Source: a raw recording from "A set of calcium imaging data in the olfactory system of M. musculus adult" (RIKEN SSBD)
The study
The authors use in vivo two-photon GCaMP imaging in adult mice to record olfactory sensory neurons, their axon terminals in olfactory bulb glomeruli, and mitral/tufted (M/T) cells, comparing activity during nasal airflow and during odors.

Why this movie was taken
It is one of a series of short scans of the dorsal bulb recording ongoing activity in M/T cell dendrites in glomeruli of an anesthetized mouse. No odor is listed; sniff times and airflow condition are unknown. The indicator is GCaMP3 (brighter when calcium rises); the mouse line is not given. Both panels show the same 509 x 56 µm strip, 0.66 µm per pixel. Top: fluorescence in gray, lightly smoothed. Bottom: dF/F against the mean of the whole movie, blurred by 5 µm: black no change, red to yellow to white increases (+12, +32, +60% or more), blue to cyan decreases (-10, -20%). Because the baseline is the movie mean, blue means below average, not necessarily inhibition. 120 frames, 0.061 s apart, 0.0 to 7.3 s. Motion and bleaching are not corrected and detector offset is not subtracted. No structures are labeled.

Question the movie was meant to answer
Does the calcium signal in M/T dendrites change during a few seconds with no listed odor, and if so, where and when?

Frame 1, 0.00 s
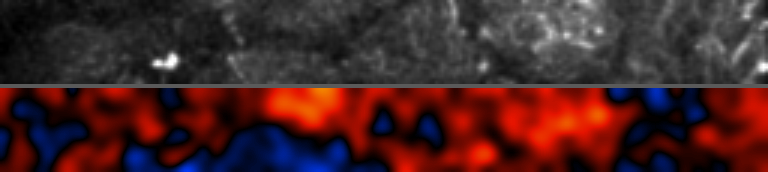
Mitral and tufted (M/T) cells are the output neurons of the olfactory bulb. Each typically sends one apical dendrite into a single glomerulus, where its tuft receives glutamate from sensory axons that share one odorant receptor. Sister cells of a glomerulus therefore share input and are further coupled by gap junctions and spilled-over glutamate, while periglomerular and short-axon cells inhibit them. Spikes and synaptic currents let calcium into the tufts and brighten GCaMP3, which smooths activity over hundreds of milliseconds. Without a listed odor, drive could come from airflow acting on mechanosensitive sensory neurons, residual odorants or intrinsic bursting; the scan asks whether such activity appears and whether glomeruli share it.

The strip crosses several rounded patches of fine neuropil, probably glomeruli, one of them much brighter and more speckled than the rest. Their calcium is already uneven: the glomerulus above a dim, dome-shaped one averages about 14% over its movie mean and reaches 20-25% in places, while the dome itself is slightly under its own mean. That sharp boundary suggests two glomeruli in different states. The speckled glomerulus is moderately elevated, by nearly 10%, and the far-left one is mixed. Bleaching could lift early frames generally, but would not explain this opposition. One frame cannot show whether calcium is rising or falling.

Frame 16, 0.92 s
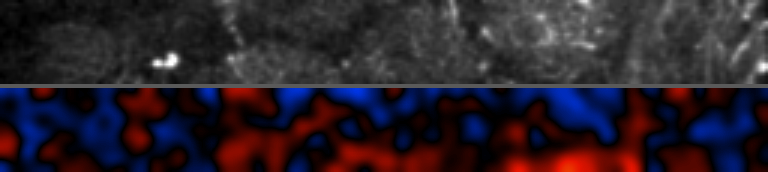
The M/T tufts of the glomerulus above the dome lose their opening elevation step by step, as GCaMP3 does when dendritic calcium clears: about 14% above the mean at 0.00 s, 10% at 0.06 s, 5% at 0.12 s and 3% by 0.25 s. The half-time of roughly 0.13 s fits the indicator, which decays over about 0.22 s in beating heart cells (PMC4630588). These sister dendrites had probably burst just before the scan. The dome beside them rises meanwhile, so the two glomeruli do follow separate courses.

The speckled glomerulus also falls from nearly 10% above its mean to about 5% below by 0.37-0.43 s, together with the middle glomerulus between it and the dome. Both recover to slightly above average near 0.55 s, dip again with the dome near 0.80 s, and are close to average by 0.92 s. Two lows about 0.37 s apart are what breathing-paced drive to M/T cells could produce. The tissue moves sideways by no more than about 0.1 µm, too little to explain the swings; a change of depth is harder to exclude.

The lower edge of the speckled glomerulus is perhaps 10-15% up at 0.92 s, a local rise only if it persists.

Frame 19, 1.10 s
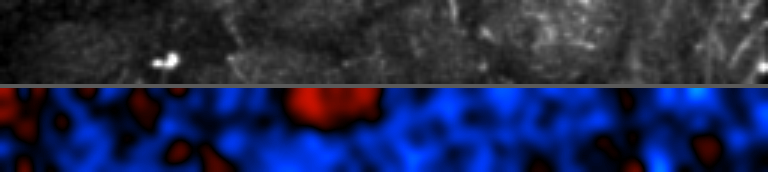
The M/T tufts of the glomerulus above the dome fire up a new calcium rise, the clearest local event so far. The signal goes from just under its mean at 0.92 s to about 8% above at 0.98 s, holds there at 1.04 s with a core of 15-20%, and is still about 4% up at 1.10 s. The fast onset suits a burst that lets calcium into sister dendrites, and the rise fills one rounded glomerulus, the same one that was elevated at 0.00 s. Sister tufts sharing one receptor's input would respond in just this way.

The dome, middle and speckled glomeruli meanwhile fall to 5-7% below their means by 1.10 s, about 0.3 s after the previous low. So these neighbours are in the low phase of a shared rhythm while this glomerulus is active on its own schedule. A displacement of the brain would have to dim nearly the whole strip and brighten one glomerulus; with sideways shifts below about 0.1 µm, that is a weaker explanation, though depth cannot be checked directly.

The possible rise along the lower edge of the speckled glomerulus was gone by 0.98 s, so it did not persist as a dendritic calcium response should.

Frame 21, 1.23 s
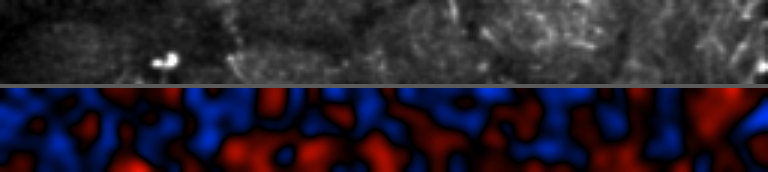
The M/T tufts of the glomerulus above the dome let their calcium rise subside over about 0.2 s, a pace that supports a genuine GCaMP3 response. The signal is still about 5% above its mean at 1.17 s and close to average by 1.23 s, with an estimated half-time of 0.15-0.2 s from its peak near 1.04 s.

The dome goes the other way in the same frames, from about 7% below its mean at 1.10 s to roughly 4% above at 1.23 s, with small parts near 10%. This is better read as two glomeruli with separate time courses than as one displacing the other: the dome is climbing out of the low it shared with the middle and speckled glomeruli, which also return to average. Lateral inhibition between the two could add to their opposition, but these frames cannot show it.

The lifting of the shared low within about 0.1 s is quick, and GCaMP3 can brighten that fast when calcium enters, so a breath-paced volley of sensory input is plausible. The neuropil among bright processes near the far right has raised patches at 1.17 and 1.23 s, but these are small and remain only a possible response.

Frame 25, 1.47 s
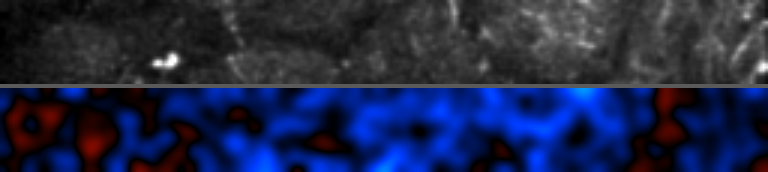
The M/T tufts of the dome, middle and speckled glomeruli go through the falling half of another shared cycle. The dome is about 4% above its mean at 1.29 s, at its mean by 1.35 s and 5% below by 1.47 s; the middle glomerulus goes from about 3% above to 6% below, and the speckled one from 1% above to 6% below. The fall is spread over three to four frames, so GCaMP3 clearing after a short bout of calcium entry could follow it, especially because the movie mean is not a resting level. The far-left glomerulus stays at its mean, which a shift of the whole tissue would not readily explain.

The lows near 0.43, 0.80 and 1.10 s and the one now forming lie roughly 0.3-0.4 s apart. Breathing in anesthetized rodents runs at 2-4 Hz, and many M/T cells lock to it without odor (PMC7378796), so breathing-paced input is a reasonable cause. No sniff record is available to confirm it, and a small breathing-linked change in depth could add to the swing.

The far-right elevation fades after 1.35 s, which leaves no sustained local response there.

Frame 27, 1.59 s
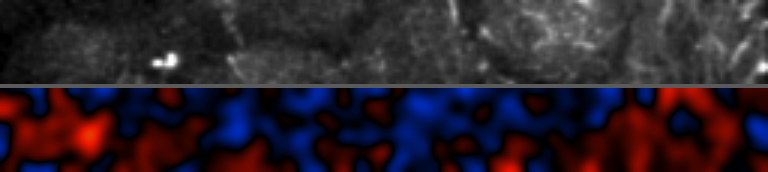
The M/T tufts of the rounded, dim glomerulus at the far left begin a rise of their own. The glomerulus is at its mean at 1.47 s, about 2% above at 1.53 s and 5% above by 1.59 s, with parts of its inner side near 10-15%. It climbs while the dome, middle and speckled glomeruli are at their lowest, so it is not simply following them. A build-up in one glomerulus over about 0.12 s would fit GCaMP3 reporting calcium entry into sister dendrites, but dim neuropil is noisy, so persistence is needed.

The dome through the speckled glomerulus reach 7-8% below their means at 1.53 s, then all recover by 6-8% in a single frame. A quick upstroke of this kind is what synchronous calcium entry at the start of a breath-paced volley should give; GCaMP3 rises in about 60 ms in heart cells (PMC4630588). Tissue returning to focus could also be abrupt, but the tissue shows no sideways shift above about 0.1 µm. The far-right neuropil brightens by only about 4% in the same frame, too little to separate from the shared upstroke.

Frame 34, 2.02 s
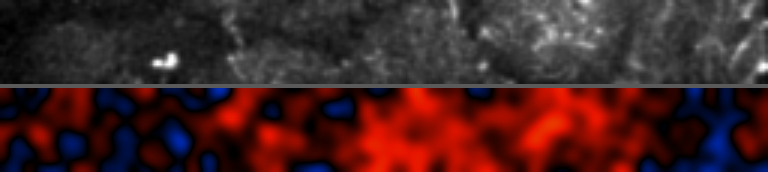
The M/T tufts of the speckled glomerulus enter a longer active phase. This neuropil goes from its mean at 1.59 s to about 6% above at 1.66 s and 8% at 1.72 s, eases to about 4% near 1.84 s and returns to 8% at 1.96 s, with parts of it near 15%. Staying raised for about 0.36 s suits GCaMP3 reporting repeated bursts in sister dendrites, with the shallow dip as the gap between two breath-paced volleys.

The dome falls to about 7% below its mean at 1.84 s and is back above it by 1.96 s, keeping the rhythm without the added elevation. The middle glomerulus does something between: about 6% above at 1.72 s, back to average by 1.84-1.90 s, then 9% above at 2.02 s. The three thus share the timing but not the level, which local differences in sensory drive or inhibition could produce and a common tissue shift would not readily explain.

The far-left glomerulus stays 3-5% above its mean until 1.78 s, touches average at 1.84 s and is raised again by 1.90 s. Its rise therefore lasted at least 0.25 s, making a weak calcium response more likely than it first seemed.

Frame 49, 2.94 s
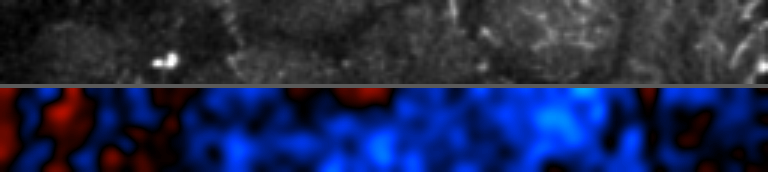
The M/T tufts of the speckled glomerulus leave their active phase and drop to a lower calcium level, the most persistent local change so far. The neuropil falls from about 7% above its mean at 2.02 s to 4% below at 2.21 s, then continues to swing with the shared rhythm around this lowered level: about 2% below at 2.33 s, 10% below at 2.58-2.64 s, 4% below at 2.70-2.76 s and 9% below at 2.94 s.

The middle glomerulus has the same lows but returns to about 6% above its mean at 2.33 s and 4% above at 2.76 s, and the dome also reaches about 6% above near 2.33-2.39 s. So the drop belongs to the speckled glomerulus, and its deepest part at 2.64 s ends sharply at the border away from the dome. Weaker shared input, periglomerular inhibition or simply a return to rest after the earlier bursts could each produce this; the frames do not separate them.

The far-left glomerulus takes a third course, staying at or slightly above its mean, by up to 6%, through most of this interval. The neuropil above the dome rises by only 3-4% at 2.58-2.70 s, too little to call a clear burst.

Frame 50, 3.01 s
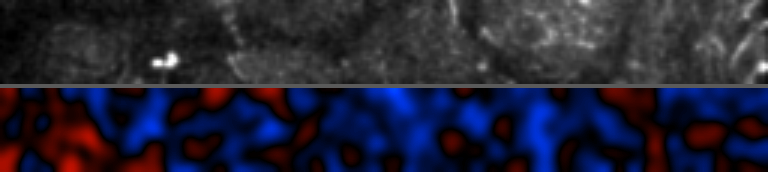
The M/T tufts of the dome, middle and speckled glomeruli start the next shared upstroke together. Within one 0.06 s frame the speckled glomerulus recovers from about 9% below its mean to 3% below, the dome from 6% to 1% below and the middle one from 7% to 3% below. GCaMP3 can rise this fast, so a volley of breath-paced input that lets calcium into all three sets of dendrites fits, and the 2.94 s low falls where the rhythm of about 0.36 s would place it. The glomerulus above the dome, by contrast, barely changes, as expected if only some glomeruli receive this drive.

The speckled glomerulus is now no lower than the middle one. That may mark the end of its low phase, but at the start of an upstroke the difference between them is small, so one frame cannot decide.

The far-left glomerulus remains about 3% above its mean, with parts near 10%. In such dim neuropil that is a weak, slow elevation at best, but it has stayed positive while its neighbours swung.

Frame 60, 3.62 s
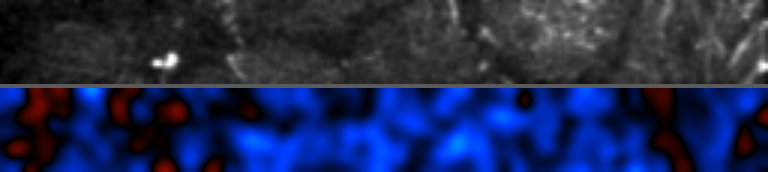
The M/T tufts of the speckled glomerulus regain a raised calcium level, resembling the active phase at 1.66-2.02 s. The glomerulus is about 5% above its mean at 3.13 s, near average at 3.25-3.31 s, and 5% above again at 3.44 s; its upper part reaches about 7% at both peaks and stays slightly raised between them. In the same dip the dome falls to about 8% below its mean at 3.25 s and the middle glomerulus to 7% below at 3.31 s. As before, the three share the rhythm, while the speckled one rides on a higher level. Repeated bursts in its sister dendrites, one per breath, could explain this.

The dome also reaches its low one frame before the middle glomerulus, a first hint that glomeruli may follow the rhythm at slightly different phases.

By 3.62 s all three are 6-7% below average. The speckled glomerulus gets there from about 3% above over two frames, a steep fall but not one that rules out GCaMP3 clearance, because its true resting level is unknown. Lows near 2.94, 3.25-3.31 and 3.62 s keep the interval near 0.35 s.

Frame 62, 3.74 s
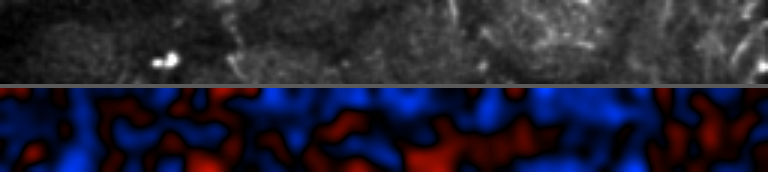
The M/T tufts of the dome, middle and speckled glomeruli begin another shared upstroke after holding a low of 6-7% below their means through 3.68 s. By 3.74 s the dome is back at its mean, the middle glomerulus 1% below it and the speckled one 2% below. A volley of breath-paced sensory input arriving at all three would brighten GCaMP3 at this speed, as at 1.59 and 3.01 s.

The recovery is uneven within glomeruli. A band up to about 8% above its mean runs through the lower part of the middle glomerulus, across the dim gap and into the lower speckled neuropil, while their upper parts remain low. Sister tufts sharing one input should not split that way, but the laser reaches different rows of the strip at different moments of the 0.06 s frame. If it reaches the lower rows last, it catches a fast upstroke there first, so the split probably reflects scan timing rather than different activity in the two halves.

No single glomerulus stands out as specifically active yet. The far-left glomerulus and the neuropil above the dome both stay a little below average and take no part in the upstroke.

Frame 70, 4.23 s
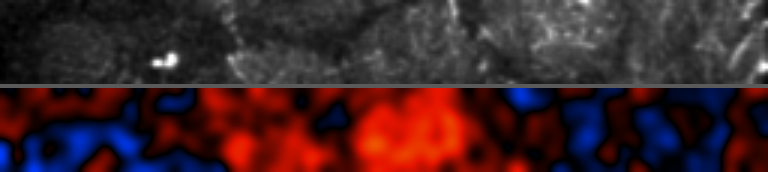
The M/T tufts of two neighbouring glomeruli rise in turn, giving the clearest local calcium events since 1 s. The glomerulus above the dome goes from its mean at 3.99 s to about 8% above at 4.05-4.11 s while the dome is still 5% below, then falls to about 2% by 4.17 s. This repeats its event at 0.98 s: a one-frame onset, confined to one rounded profile and out of step with its neighbours. A burst in its sister dendrites is the simplest explanation.

The middle glomerulus, slightly below its mean at 3.99-4.05 s, is about 9% above by 4.17 s and 12% by 4.23 s, with parts near 15-18%. The dome joins at about 8%, but the speckled glomerulus stays at its mean, and the rise weakens sharply at the dim gap before it. Sister dendrites receiving a strong volley on this breath could produce that, at a speed GCaMP3 permits.

On the preceding cycle, at 3.80 s, the middle and speckled glomeruli rose together while the dome reached only about 2%. The glomeruli recruited by each cycle therefore change, which varying input or inhibition explains more easily than a uniform shift of tissue.

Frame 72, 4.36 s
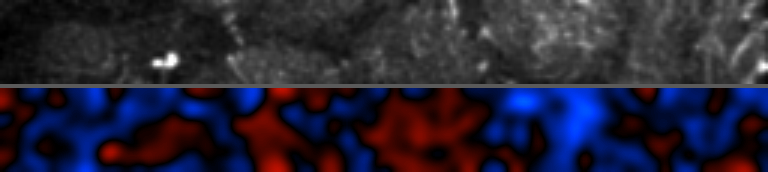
The M/T tufts of the middle glomerulus let their calcium rise subside, from about 12% above the mean at 4.23 s to 9% at 4.29 s and 3% at 4.36 s. In earlier cycles this glomerulus bottomed out 6-8% below its mean; measured from there, the signal has halved in about 0.13 s, within the range already seen in the glomerulus above the dome. The fall is therefore compatible with GCaMP3 clearing after one strong burst, although a small change in depth cannot be excluded.

The border with the speckled glomerulus remains sharp at the dim gap throughout. The speckled glomerulus never joined this upswing: it peaked near its mean around 4.17 s and is now about 5% below, its upper part 7% below. Its sister cells probably received less drive on this breath, or more inhibition, than those of the middle glomerulus. The dome declines alongside the middle glomerulus, from about 8% to 2% above.

This low again comes on schedule, about 0.3 s after the one at 4.05 s. The neuropil above the dome is near its mean, so its brief rise has ended.

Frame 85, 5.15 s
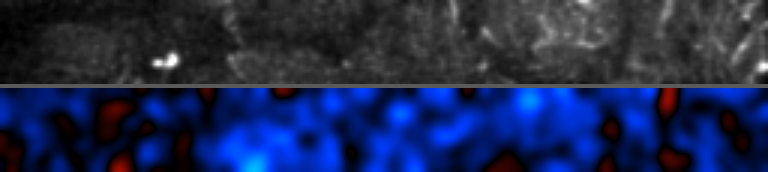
The M/T tufts of the dome, speckled and middle glomeruli share the broadest calcium rise since the early frames, and do not start quite together. The dome is already about 5% above its mean at 4.42 s and peaks near 12% at 4.54 s; the speckled glomerulus goes from 5% at 4.48 s to 11% at 4.54 s; the middle one is only 1% up at 4.48 s and peaks near 8% at 4.60 s. Parts of each reach nearly 20%. The neuropil above the dome stays at its mean and the far-left glomerulus barely changes. A strong breath-paced volley that recruits some glomeruli, each with its own delay, could produce this; M/T cells are known to lock to different phases of the sniff (PMC7378796).

The rise subsides over about 0.2 s, to 3-4% below the mean in the speckled and middle glomeruli by 4.78 s. A weaker rise follows around 4.91-4.97 s, strongest in the dome and middle glomerulus, and by 5.15 s all three are 6-9% below. Lows near 4.36, 4.78 and 5.15 s keep the rhythm.

The middle glomerulus, back near average at 4.42-4.48 s, rose again on this cycle, so its 4.23 s event was one burst in a series rather than a sustained response.

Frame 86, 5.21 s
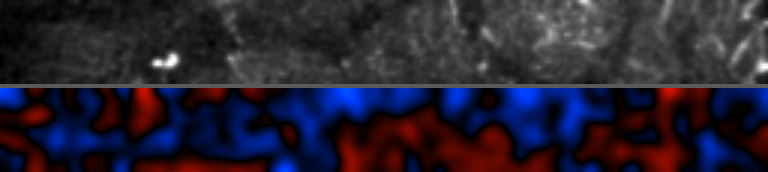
The M/T tufts of the dome and middle glomerulus start another upstroke, leaving the shared low of 5.15 s within one 0.06 s frame: the dome goes from about 9% below its mean to 2% below, the middle glomerulus from 6% below to 1% above. The speckled glomerulus follows, its lower part reaching the mean while its upper part is still about 4% below. A quick common onset like this fits calcium entering on a breath-paced volley of input, at a speed GCaMP3 permits.

The raised zone again occupies the lower part of the middle glomerulus and continues across the dim gap into the lower speckled neuropil, as it did at 3.74 s. Coupled sister dendrites should brighten through their whole glomerulus, so the split is probably scan timing: if the lower rows are read last, they catch a fast upstroke that the upper rows, read up to 0.06 s earlier, have not yet shown. The repeat at the same point of the cycle supports that over a local response.

The neuropil above the dome, about 4-5% below its mean, does not take part. There is still no sustained response in any one glomerulus.

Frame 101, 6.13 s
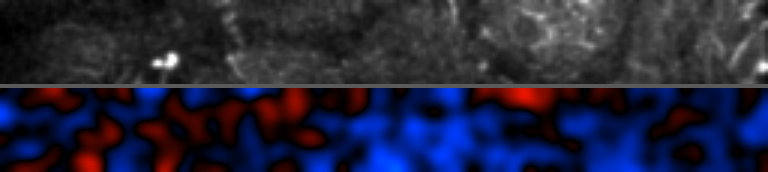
The M/T tufts of the dome, middle and speckled glomeruli rise and fall together once more, then the next cycle recruits a different set. All three are at or below their means at 5.52 s; by 5.64 s the dome is about 11% above, the upper speckled neuropil 10% and the middle glomerulus 6%, with parts of each near 13-16%. The dome has lost most of this by 5.71 s, while the upper speckled neuropil holds 9% for another frame, and all are 3-5% below by 5.83 s. Such a staggered decline over 0.2 s fits bursts of different length in separate sets of sister dendrites.

On the following upswing, at 6.01 s, the dome is about 9% above its mean, reaching 20% at its far end, and the far-left glomerulus stays about 4% up from 5.95 to 6.07 s. The middle and speckled glomeruli manage only 1-2%. By 6.13 s the dome is slightly below average and the middle glomerulus about 6% below. Varying sensory drive or inhibition from breath to breath could select glomeruli in this way; a uniform tissue shift should affect the same ones each time.

The speckled glomerulus's upper edge alone is raised at 6.13 s, too small a part to suggest shared sister-cell activity.

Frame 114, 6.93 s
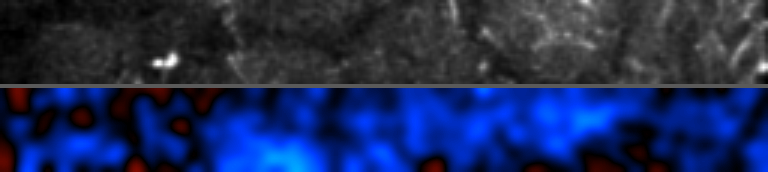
The M/T tufts of the glomerulus above the dome build the longest calcium rise it has shown. The signal is about 3-4% above its mean at 6.32-6.38 s, 7-8% at 6.44-6.50 s and 10-11% at 6.56-6.63 s, then fades to about 1% by 6.81 s. It climbs straight through the low at 6.50 s, when the middle glomerulus falls to about 5% below its mean, so it does not follow the shared rhythm. Repeated bursts in its sister dendrites, adding up because GCaMP3 clears slowly, could build such a rise.

The dome is raised at the same time, about 6% above its mean at 6.26 s, still 4% at 6.50 s and about 11% at 6.63 s. Two adjacent glomeruli active together could share input timing, or some of their neuropil may overlap in the imaged plane; the frames cannot tell. The boundary with the middle glomerulus is sharp at 6.50-6.56 s.

The dome then declines over about 0.3 s to 10% below its mean at 6.93 s, as the middle and speckled glomeruli also reach a low. The speckled glomerulus's upper edge stays slightly raised through several frames until 6.69 s, perhaps a few dendrites, but it lies at the limit of the strip.

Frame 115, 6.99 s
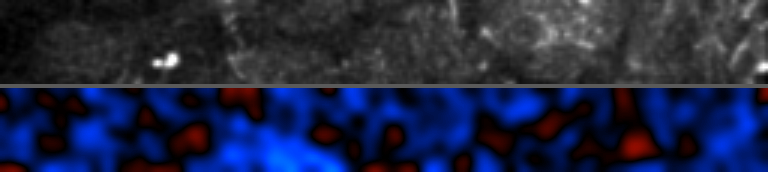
The M/T tufts of the speckled glomerulus lead the recovery from the 6.93 s low: its upper part goes from about 9% below its mean to 3% below in one 0.06 s frame, and its lower part to near average. The middle glomerulus recovers partly, from about 6% to 3% below. As at 3.01 and 5.21 s, this quick common onset fits calcium entering with the next breath-paced volley, and the low came on schedule. A small change in depth could contribute, but the tissue again shows no measurable sideways shift.

The dome behaves differently. It was among the first to recover in several earlier cycles, yet it now remains about 8% below its mean, its lower part lowest of all. After its strong activity at 6.26-6.69 s its sister cells may be inhibited or less responsive, or this breath may simply be driving them less. One frame cannot separate those.

The glomerulus above the dome stays about 4% below its mean and does not join. The small raised spot just beyond the speckled glomerulus covers too little neuropil, for only one frame, to count as a dendritic response.

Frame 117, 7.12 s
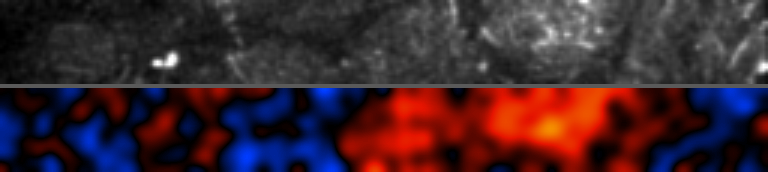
The M/T tufts of the speckled glomerulus and its middle neighbour brighten together in one of the strongest calcium rises of the scan. The upper speckled neuropil goes from about 3% below its mean at 6.99 s to 6% above at 7.05 s and 14% at 7.12 s, with parts near 20-25%; the lower speckled neuropil reaches about 7% and the middle glomerulus about 7-8%. A build-up over two frames is a pace GCaMP3 permits, and common breath-paced input could recruit both.

The dome's sister dendrites do not join: they stay 4-5% below their mean, and the rise stops at the dome's border with the middle glomerulus. The dome rose with these two at 4.54 and 5.64 s, so it is missing a cycle that its neighbours take part in. The far-left glomerulus and the neuropil above the dome are also a few percent low. Differences in drive or inhibition between glomeruli explain this better than tissue movement, which should act on the dome too.

The dim gap between the two active glomeruli brightens as well, by about 6%, probably from out-of-focus light or fine dendrites crossing it. With under 0.2 s left, persistence can hardly be tested.

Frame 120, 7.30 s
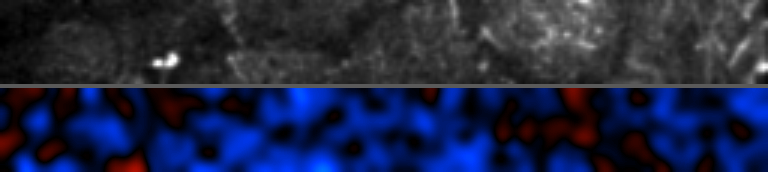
The M/T tufts of the speckled glomerulus keep their raised calcium longer than their middle neighbour, but lose it before the scan ends. The middle glomerulus falls from about 5% above its mean at 7.18 s to average at 7.24 s and 4% below at 7.30 s, while the upper speckled neuropil holds about 12% and then 9% before it too returns to its mean. This staggered decline suits GCaMP3 clearing after bursts of different strength or length in two sets of sister dendrites. The last step in the speckled neuropil, about 9% in one frame, is steeper than the other declines, so noise or slight movement may have added to it. The dome, 6-9% below its mean throughout, sat out this cycle.

Over 7.3 s the dome, middle and speckled glomeruli rose and fell about every 0.36 s, a plausible breathing rate, with strengths that varied from cycle to cycle and from one glomerulus to the next. The far-left glomerulus hardly followed this rhythm, and the one above the dome showed brief rises of its own. With sideways movement of only about 0.1 µm or less, dendritic calcium is the likelier main source. A sniff record and a calcium-insensitive reference would be needed to prove the link to breathing.

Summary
Mitral and tufted (M/T) cells carry the olfactory bulb's output. Sister cells receive one receptor's input in a shared glomerulus, so synaptic drive and spiking should raise GCaMP3 signal across that glomerulus and decay over hundreds of milliseconds. Here two kinds of activity appear. The dome, middle and speckled glomeruli rise and fall with a regular rhythm: 19 lows about 0.36 s apart (2.75 Hz). It is strong within these glomeruli and weak or absent in the far-left glomerulus and the one above the dome. The dome runs roughly 30 ms ahead of the middle glomerulus, an estimate with wide scatter.

The glomerulus above the dome instead shows brief rises of its own at 0.00, 0.98-1.17, 4.05-4.11 and 6.32-6.75 s, which decay with half-times of about 0.1-0.2 s, as GCaMP3 should. The rhythm's strength also varies by glomerulus: the speckled one was raised at 1.66-2.09 s, low at 2.21-3.01 s and raised again at 3.13-3.50 s; the middle one led at 4.17-4.29 s; the dome was raised at 6.26-6.75 s; and the speckled and middle ones rose at 7.05-7.18 s without the dome.

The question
Yes, very probably. The signal changes without a listed odor, by roughly 5-15% when averaged over a glomerulus and up to about 20-25% in places, chiefly from the dome through the speckled glomerulus and above the dome. Dendritic calcium is the likelier main source: the changes follow glomerular borders, neighbouring glomeruli differ in timing and strength, and sideways movement is about 0.1 µm or less. Falls below the movie mean are not too quick for GCaMP3, because that mean is not a resting level. Two cautions remain. Small depth changes cannot be measured in one plane and may add to the rhythm, and without a sniff record its link to breathing or airflow is inferred.

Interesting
1. A 2.75 Hz rhythm fits breathing in anesthetized rodents (2-4 Hz), to which many M/T cells lock without odor (PMC7378796), perhaps through mechanosensitive sensory neurons (PMC5179112). Three other scans of the series show similar rhythms, at 2.8-2.9 Hz, limited to part of the strip in one and with glomeruli up to about 0.1 s apart in another. I am confident of the rhythm, fairly confident that it is neural, and less sure that airflow drives it. Recording respiration, imaging a calcium-insensitive red marker and blocking the nostril would test this.

2. The glomerulus above the dome seems to ignore the rhythm yet bursts on its own. Its receptor may respond weakly to airflow, while intrinsic bursting or residual odorant drives its sister cells; this is a guess from four events. Longer recordings with sniff timing and clean air would show whether the events are random or tied to particular breaths.

3. A compact, very bright body between the far-left glomerulus and the dome looks almost unchanged in the frames. It could be a calcium-loaded or unhealthy cell, heavy indicator expression or autofluorescent material; I cannot tell which, and its core sits at the display limit throughout, so changes could be hidden. A depth stack, emission spectrum and unsaturated trace would help.

